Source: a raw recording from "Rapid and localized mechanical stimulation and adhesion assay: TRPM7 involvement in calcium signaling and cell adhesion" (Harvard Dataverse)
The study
The authors vibrate a soft gel with a glass probe close to a cultured human umbilical vein endothelial cell (HUVEC) and record intracellular calcium. One series varies the gel coating to change adhesion; another uses siRNA against the ion channel TRPM7.

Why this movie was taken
It is one of many single-field recordings, collected to compare calcium between conditions. This one is from the coating series: a 20 kPa polyacrylamide gel with 5% of the normal fibronectin, no crosslinker and no siRNA. Left: DIC. Right: same field, YPet/ECFP ratio of the Cameleon sensor (higher = more calcium), log colour scale: blue 1.5 or less, cyan 2.0, green 2.7, yellow 3.7, red 5 or more. Brightness follows sensor fluorescence; colour in dim areas is unreliable. Widefield, 40x; pixel size not recorded (about 0.4 µm, inferred). There are 23 unevenly spaced frames over 372 s: every 30 s to 120 s, a pause, then from 192 s every 5-10 s, with a last 30 s step. The stimulus (about 207 Hz, probe about 6 µm from the cell edge) fell in the pause, between frames 5 and 6; it was not filmed and the probe position was not logged. Fluorescence was smoothed and background-subtracted, without bleach or drift correction.

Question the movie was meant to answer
Does the calcium ratio in this cell differ before and after the vibration and, if so, where and for how long?

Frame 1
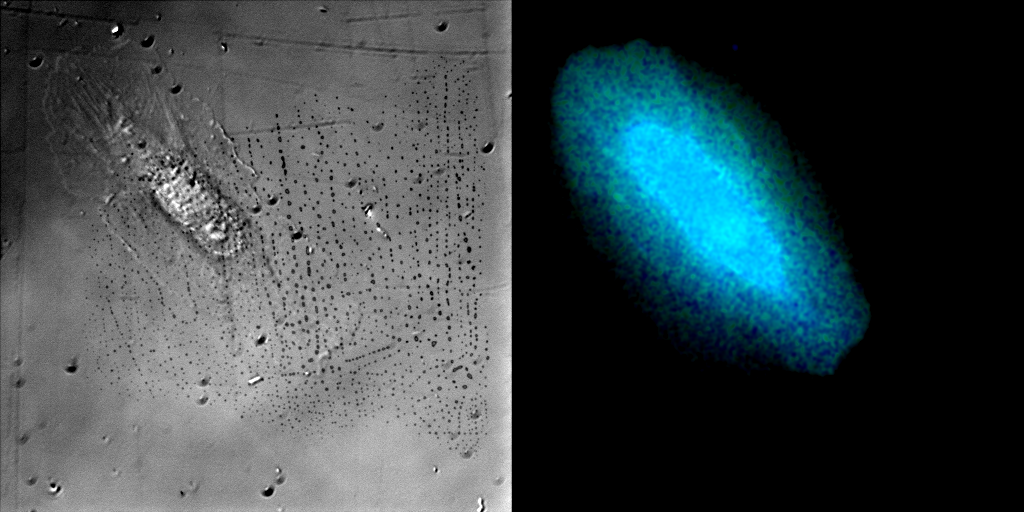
This is a single HUVEC, a vessel-lining cell, gripping a soft gel through integrins that bind fibronectin and connect to contractile actin. Endothelial cells normally keep cytosolic calcium low by pumping it out across the plasma membrane and into the ER. Stretch can let it back in through mechanosensitive channels, with TRPM7 one candidate, and IP3 receptors on the ER can amplify the entry. Calcium binding folds the Cameleon sensor, bringing ECFP and YPet closer together and raising their ratio. The vibration will shake the gel, and so pull on the adhesions. With 5% of the usual fibronectin there are probably fewer such links, so the pull may reach the channels less effectively. TRPM7 has not been knocked down here.

The cell is well spread despite the sparse coating: DIC shows an elongated, granular, organelle-rich body with thin lamella around it, and straight ribs running toward one end that are probably actin bundles. Before stimulation the cell looks to be at rest, with a ratio a little under 2 throughout the body and no hot spot or wave. The body is brighter mainly because it is thicker and holds more sensor, so the mottled edge cannot be read as local calcium differences. One frame cannot show whether this baseline is steady.

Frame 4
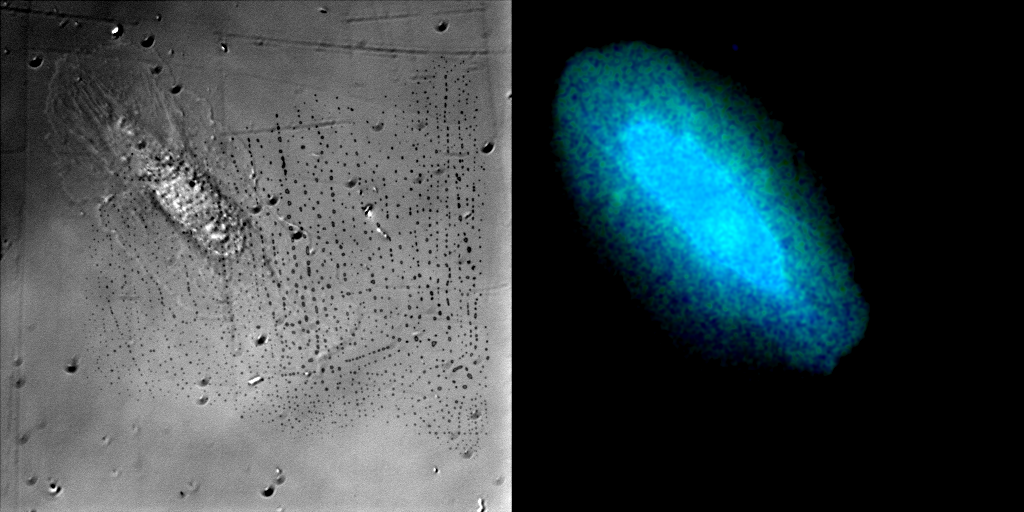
The cell is holding calcium at a steady resting level, with leak into the cytosol balanced by pumping out and into the ER. Across four samples taken 30 s apart (90 s by the recording schedule), the body and both ends stay at a ratio of about 1.8-1.95, with no spike or wave. This gives a short, flat baseline to set against the vibration, although a calcium blip lasting less than 30 s could fall between samples.

One refinement to the first note: the body is not perfectly uniform. A patch toward its lower end reads slightly higher, about 1.95, but it is there from the start and does not grow, so it is not a signalling event. It could reflect local differences in sensor environment or cell thickness as easily as calcium.

The cell is still alive and moving at rest. Granules in the organelle-rich body shift, and the ruffled lamella edge beside it becomes less distinct, probably through slow actin turnover, though a small focus change could contribute. The lamella at the end rich in actin ribs has also begun to draw in slightly, by roughly 1 µm if the inferred scale is right. The calcium ratio does not visibly follow this remodelling.

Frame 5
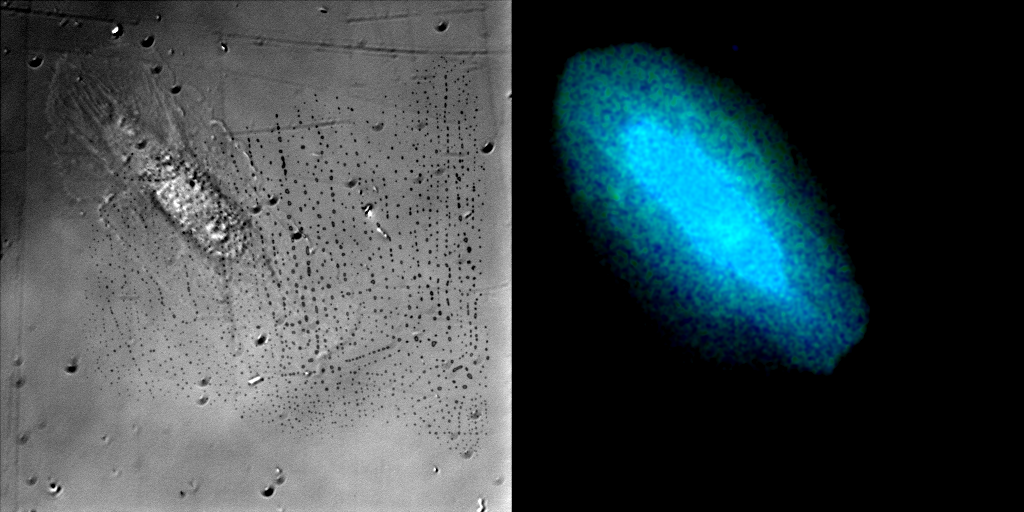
The cell is still at rest: influx and pumping remain in balance as the baseline ends at 120 s. This is the last frame before the vibration. The body stays at a ratio just under 2, and the slightly higher patch toward its lower end has neither grown nor spread. Any lift across the body is too slight to call a rise, and nothing suggests IP3-receptor release or channel opening. The next frame comes about 72 s later, so the earliest response may be missed.

The ruffled lamella edge beside the body is distinct again, and the sensor image carries a faint matching line. This weakens my earlier reading of it as progressive loss. Probably the membrane is ruffling reversibly as actin turns over, though focus could also contribute. The lamella at the far, ribbed end keeps creeping inward, so this slow withdrawal is already under way before any vibration. The calcium ratio again does not visibly follow.

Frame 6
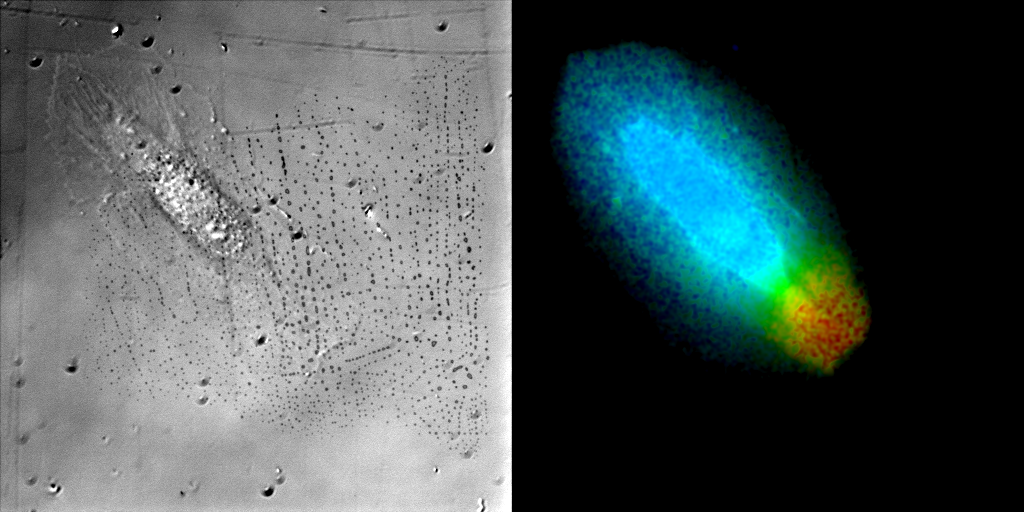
The cell now has a large calcium rise confined to one end. In this first frame after the vibration (192 s by the recording schedule, 72 s after the last baseline), the thin tip beyond the lower end of the body has gone from about 1.85 to a ratio of roughly 4.1-4.4. It is a coherent patch, not dim-area noise, though its exact value is less certain there. With its flanks, about a fifth of the cell's footprint is above 2.2. The signal falls steeply toward the body, whose lower end reads only about 2.1, and the rest of the cell stays just under 2.

Calcium is probably entering locally, through mechanosensitive channels such as TRPM7 or a membrane strained by the probe, while buffers and pumps limit its spread. In HUVECs on fully coated gels shaken in a similar way, most cells raised calcium throughout. Blocking phospholipase C, emptying the ER or weakening contractility left mostly local rises (PMC3203865). So entry without much ER amplification would fit here, but a wave just starting from IP3-receptor release would look the same in one frame. The probe may have been near this end, but its position was not logged.

A ruffle beside the lower body has become more distinct in DIC, matched by a brighter line in the sensor image, while the one higher up the same flank has partly flattened. Sparse fibronectin evidently did not prevent a strong local response.

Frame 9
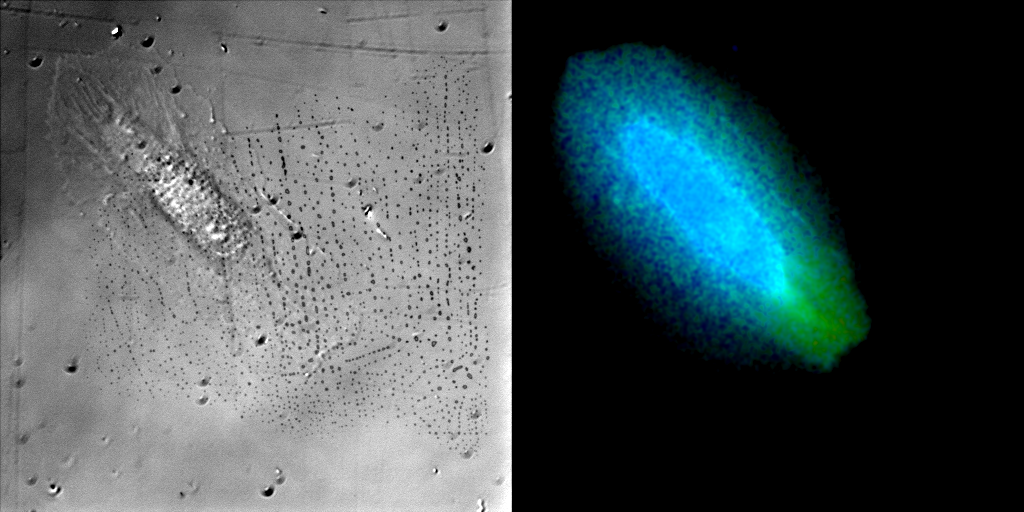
The cell is clearing calcium from its tip faster than calcium enters. Over 20 s (192 to 212 s by the schedule) the tip ratio falls only slightly at first, to about 4.0, then through about 3.6 to roughly 2.6-2.7, still above rest. Half of the initial excess in ratio is gone about 15 s after it was first seen. Entry has probably slowed or stopped, through channel closure or membrane resealing, while plasma-membrane pumps and ER uptake remove the excess. Near-saturation of the sensor could make the early fall look slower than it was.

No front crosses the body, most of which stays just under 2. Its lower end goes on rising for the first 5 s, from about 2.1 to 2.2, while the tip is already falling, then returns to about 1.9. That is what a little calcium diffusing inward and being buffered would do. This weakens my earlier suggestion of a wave just starting, though ER release confined to the tip remains possible.

The tip margin is being reshaped: the sensor-filled edge sinks slightly along its side, while one corner stays pushed out beyond its resting outline. Other cells use local calcium to drive myosin-based edge retraction (PMC4421034), but here the link is a guess. DIC shows the body intact and still spread, so calcium is recovering without visible collapse.

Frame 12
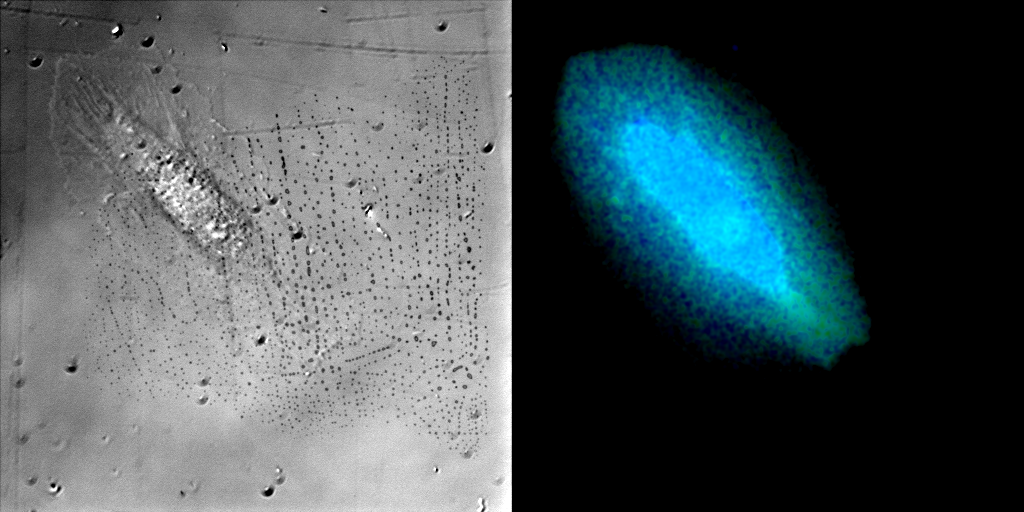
The cell has cleared most of the remaining excess calcium from its tip, and recovery is slowing as it nears rest. The tip falls from about 2.6 to roughly 2.0-2.15 over another 30 s (212 to 242 s), with the largest drop in the first step and smaller ones after; rest was about 1.85. That slowing fits pumps working less hard as calcium falls, while local buffers release what they had bound; a small continuing leak or slow unbinding from the sensor could add to the tail.

The body stays just under 2, and its slightly higher patch matches the baseline, so there is no sign of a second release or a delayed wave. The response has remained local throughout.

The tip is remodelling its margin rather than collapsing. One corner extends further, reaching roughly 3 µm beyond its baseline position if the inferred scale is right, while the edge beside it draws in by a micrometre or so, leaving a shallow notch. Local actin-driven protrusion next to a small retraction would produce this. It follows the calcium peak, but timing alone does not make calcium the cause.

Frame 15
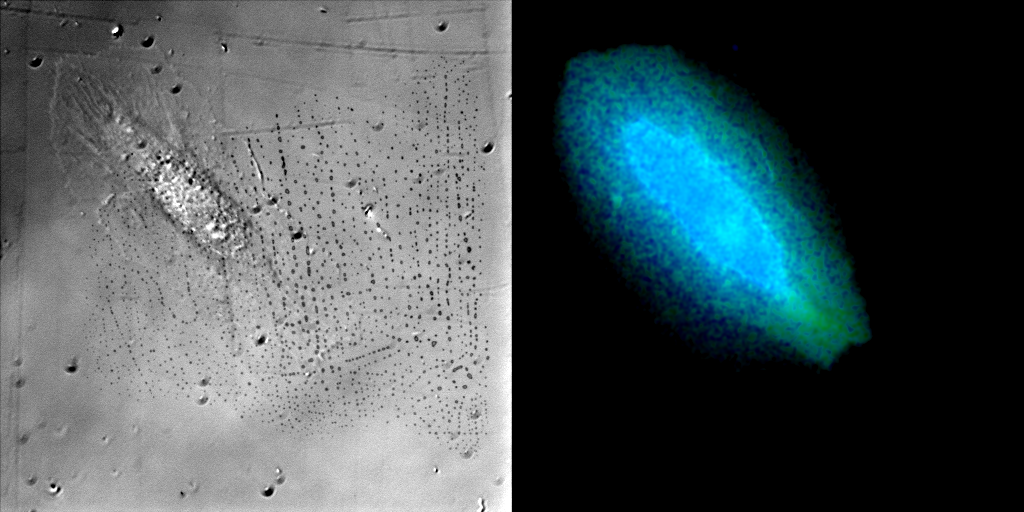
The cell has stopped clearing calcium from its tip, and entry or release there is slightly outpacing removal again. Over three 10 s steps (to 272 s) the tip ratio climbs from about 2.0-2.15 to roughly 2.2-2.3, far below the first peak. The rise is small, but it builds in the same place over successive frames. The body stays just under 2, so bleaching or a cell-wide sensor change is unlikely to explain it. Probably a leak persists at the strained membrane, channels there have partly reopened, or nearby ER is releasing a little calcium. The ratio cannot separate these. This corrects my last note: the tip was not simply settling back to rest.

The cell also forms a narrow ridge in the thin lamella beside the body, sharp in DIC and matched by a line that strengthens in the sensor image. It is probably a membrane ruffle pushed up by actin. Its lamella shows no clear calcium rise, so a link to the tip signal is unproven.

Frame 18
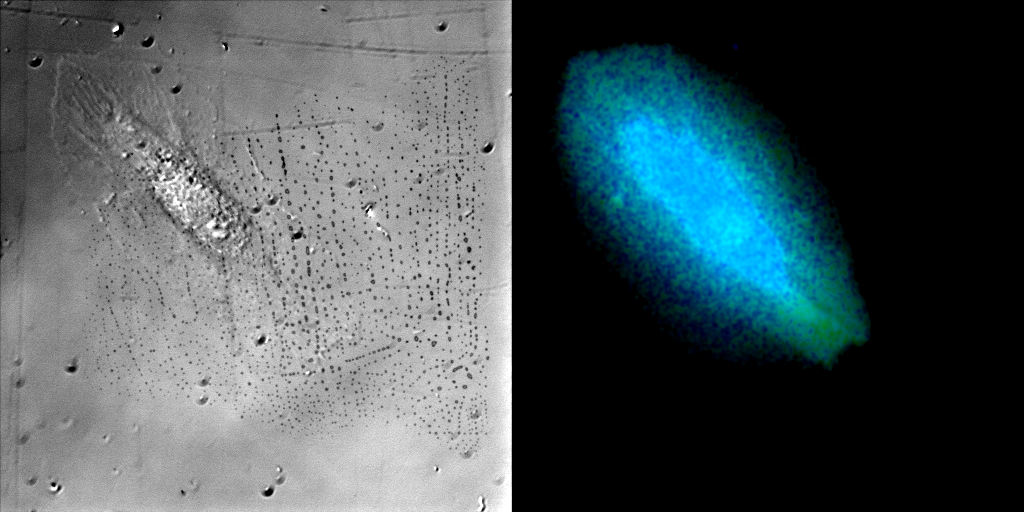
The cell is now holding calcium at its tip slightly above rest, with entry or release there roughly matching removal. The small second climb has levelled off: over three more 10 s steps (to 302 s) the tip ratio stays near 2.2-2.3 and dips slightly in the last, with no new peak. Pumps had already cleared most of the first rise, so a level that persists this long probably needs a continuing source, such as a small leak through strained membrane or partly open channels, or slow ER release. Slow unbinding from buffers alone would more likely give a continued decline. The body stays just under 2, so this source remains too weak, or too well buffered, to raise calcium across the cell.

The narrow ridge in the lamella weakens in DIC, but its faint sensor line is still there. This fits a ruffle beginning to flatten as its actin turns over. The organelle pattern in the body also changes abruptly in the last frame while the sensor image does not move, so a focus shift probably contributes. Nothing here links the ruffle to the tip calcium.

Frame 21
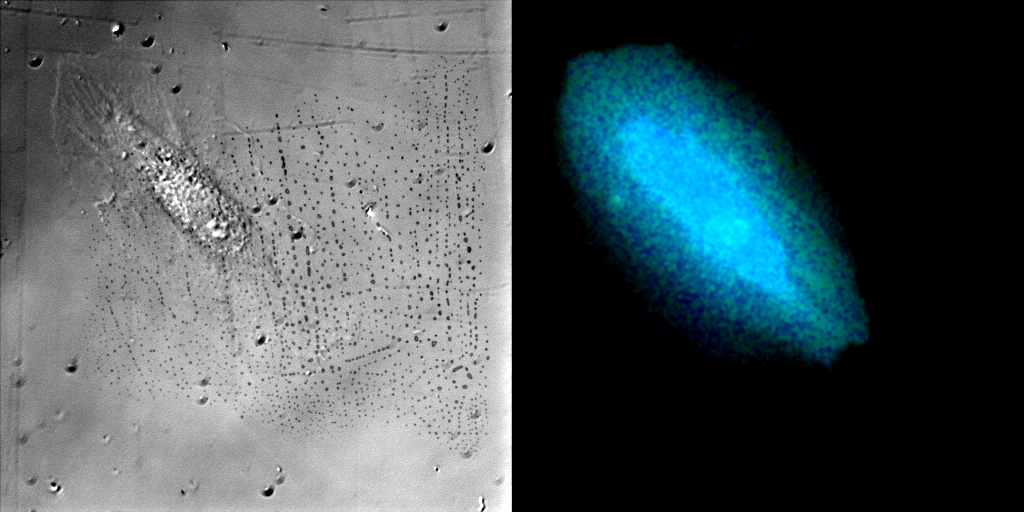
The cell is now clearing the leftover calcium from its tip, as removal again outpaces entry or release. Over three more 10 s steps (to 332 s), the tip ratio is unchanged at first, then falls from about 2.1 to roughly 1.9, close to its resting 1.85 and to the thin lamella around it. The patch has almost merged with its surroundings by the last frame. Whatever fed the plateau has probably weakened or stopped, through channel closure, membrane resealing or the end of slow ER release, while pumps kept working. This makes a lasting membrane leak less likely than I suggested.

The body stays just under 2, and its slightly higher patch only flickers, so the tip's fall is not a cell-wide drop from bleaching. Nor has calcium simply spread inward to raise the body visibly.

The cell stays spread, and the reshaped tip, with its extended corner and shallow notch, changes little as calcium falls. The remodelled edge therefore outlasts most of the calcium signal. One near-baseline frame cannot show that the recovery will hold.

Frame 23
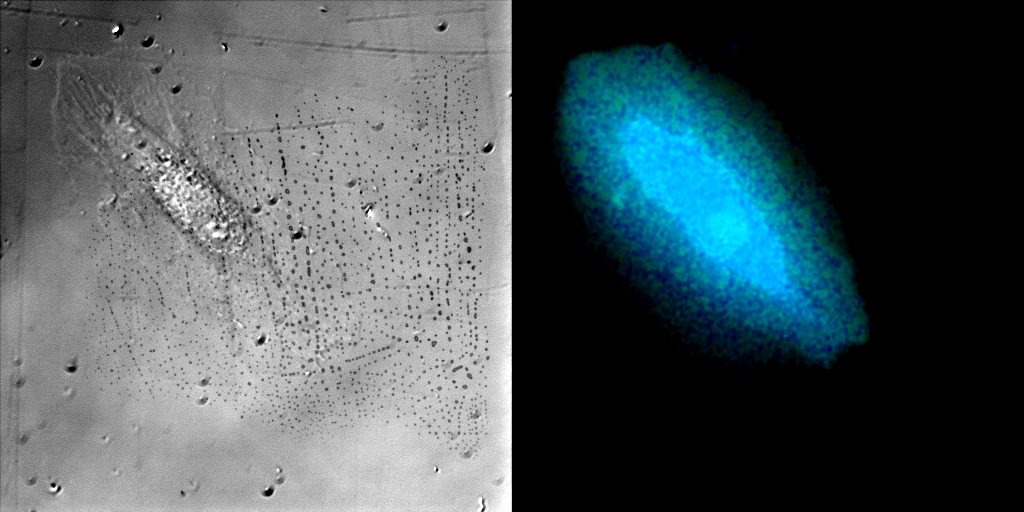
The cell has held its recovery. Calcium entry and removal at the tip are again in balance near the resting level, as elsewhere in the cell. The tip ratio reads about 1.95 after one short step and about 1.87 after the last 30 s step, against 1.85 before the vibration, and is hard to tell from the surrounding lamella. This answers the doubt in my last note and argues against a substantial leak persisting there, although a brief blip within that 30 s could be missed. The body remains just under 2, with its higher patch unchanged.

The cell also stays spread, and a ruffle reappears briefly on its flank, so edge activity continues at resting calcium. The sharper body margin in DIC is probably focus. The far, ribbed end has drawn in about 3 µm since the start, if the inferred scale is right, continuing what began before the vibration.

Overall, calcium differs clearly after the vibration only at the tip and its immediate surroundings: high at 192 s, partly rebounding, and near rest by about 332 s. The lift was therefore visible for at least about 130 s, with its onset unseen. Local entry, contained by buffers and pumps, fits best, but neither TRPM7 nor membrane damage is identified, and one cell without an unvibrated control cannot prove causation.

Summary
This endothelial cell keeps cytosolic calcium low by balancing leak and entry against pumping out and into the ER. Mechanical pull can disturb that balance where adhesions or membrane are strained. Through the baseline (0-120 s by the schedule; labels 0-68 s), the cell held a ratio just under 2. At 192 s (label 85 s), the first frame after vibration, the tip beyond the lower end of the body was at about 4.1-4.4, while most of the body stayed near rest. The cell halved that excess in about 15 s and cleared the tip to about 2.0-2.15 by 242 s (label 186 s). A smaller second climb followed to about 2.2-2.3 at 272-292 s (labels 237-271 s), dipping slightly by 302-312 s (labels 287-304 s). The tip neared rest by 332 s (label 338 s) and read about 1.87 at 372 s, against 1.85 before. Local entry, contained by buffers and pumps, is probable; local ER release remains possible. The cell stayed attached and spread, but reshaped its tip margin as calcium fell.

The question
Partly answered. Calcium clearly differs before and after the vibration, but only in the tip, its flanks and the junction beside it. The baseline frames (labels 0-68 s) show no lift there; label 85 s shows the peak, 186 s incomplete clearance, 237-271 s the small rebound plateau, and 338-372 s near-complete recovery. The elevation was therefore visible for at least about 130 s. The body shows only a slight rise at its lower end (to about 2.2), gone within about 20 s; the far third of the cell does not rise. The unfilmed 72 s hides the onset, true peak and any early wave that had already ended. Without a logged probe position or an unvibrated control, the movie cannot establish cause, identify TRPM7 or show an effect of coating.

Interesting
First, tip calcium recovers in two phases. Channels may reopen, or nearby ER may release calcium late. The rebound is small but consistent over several frames, so I am fairly confident of it, but not of its source. Removing external calcium, or blocking IP3 receptors, in repeated trials would separate these.

Second, the body barely responds beside a strongly raised tip. In a similar assay on fully coated gels, 80% of HUVECs responded throughout and 20% only locally; blocking phospholipase C, emptying the ER or inhibiting contractility made most responses local (PMC3203865). Here entry may therefore have failed to trigger ER release, perhaps because sparse adhesions pass on less force; buffers and pumps may also contain it. Containment is clear at this sampling; its mechanism is a guess. Faster imaging, with ER calcium recorded alongside and PMCA or SERCA inhibited, would test it.

Third, the tip pushes out one corner by roughly 3 µm, if the inferred scale is right, and draws in the edge beside it, leaving a notch that persists after most of the calcium has cleared. Local calcium could drive this through myosin and actin (as in migrating cells, PMC4421034), or the gel's shaking could have moved the adhesions. I am confident of the shape change, but not of its cause. By contrast, the slow drawing-in of the opposite end starts before the vibration, and ruffles beside the body come and go throughout, so neither can be credited to it. Actin and paxillin imaging, with unvibrated controls, would help.

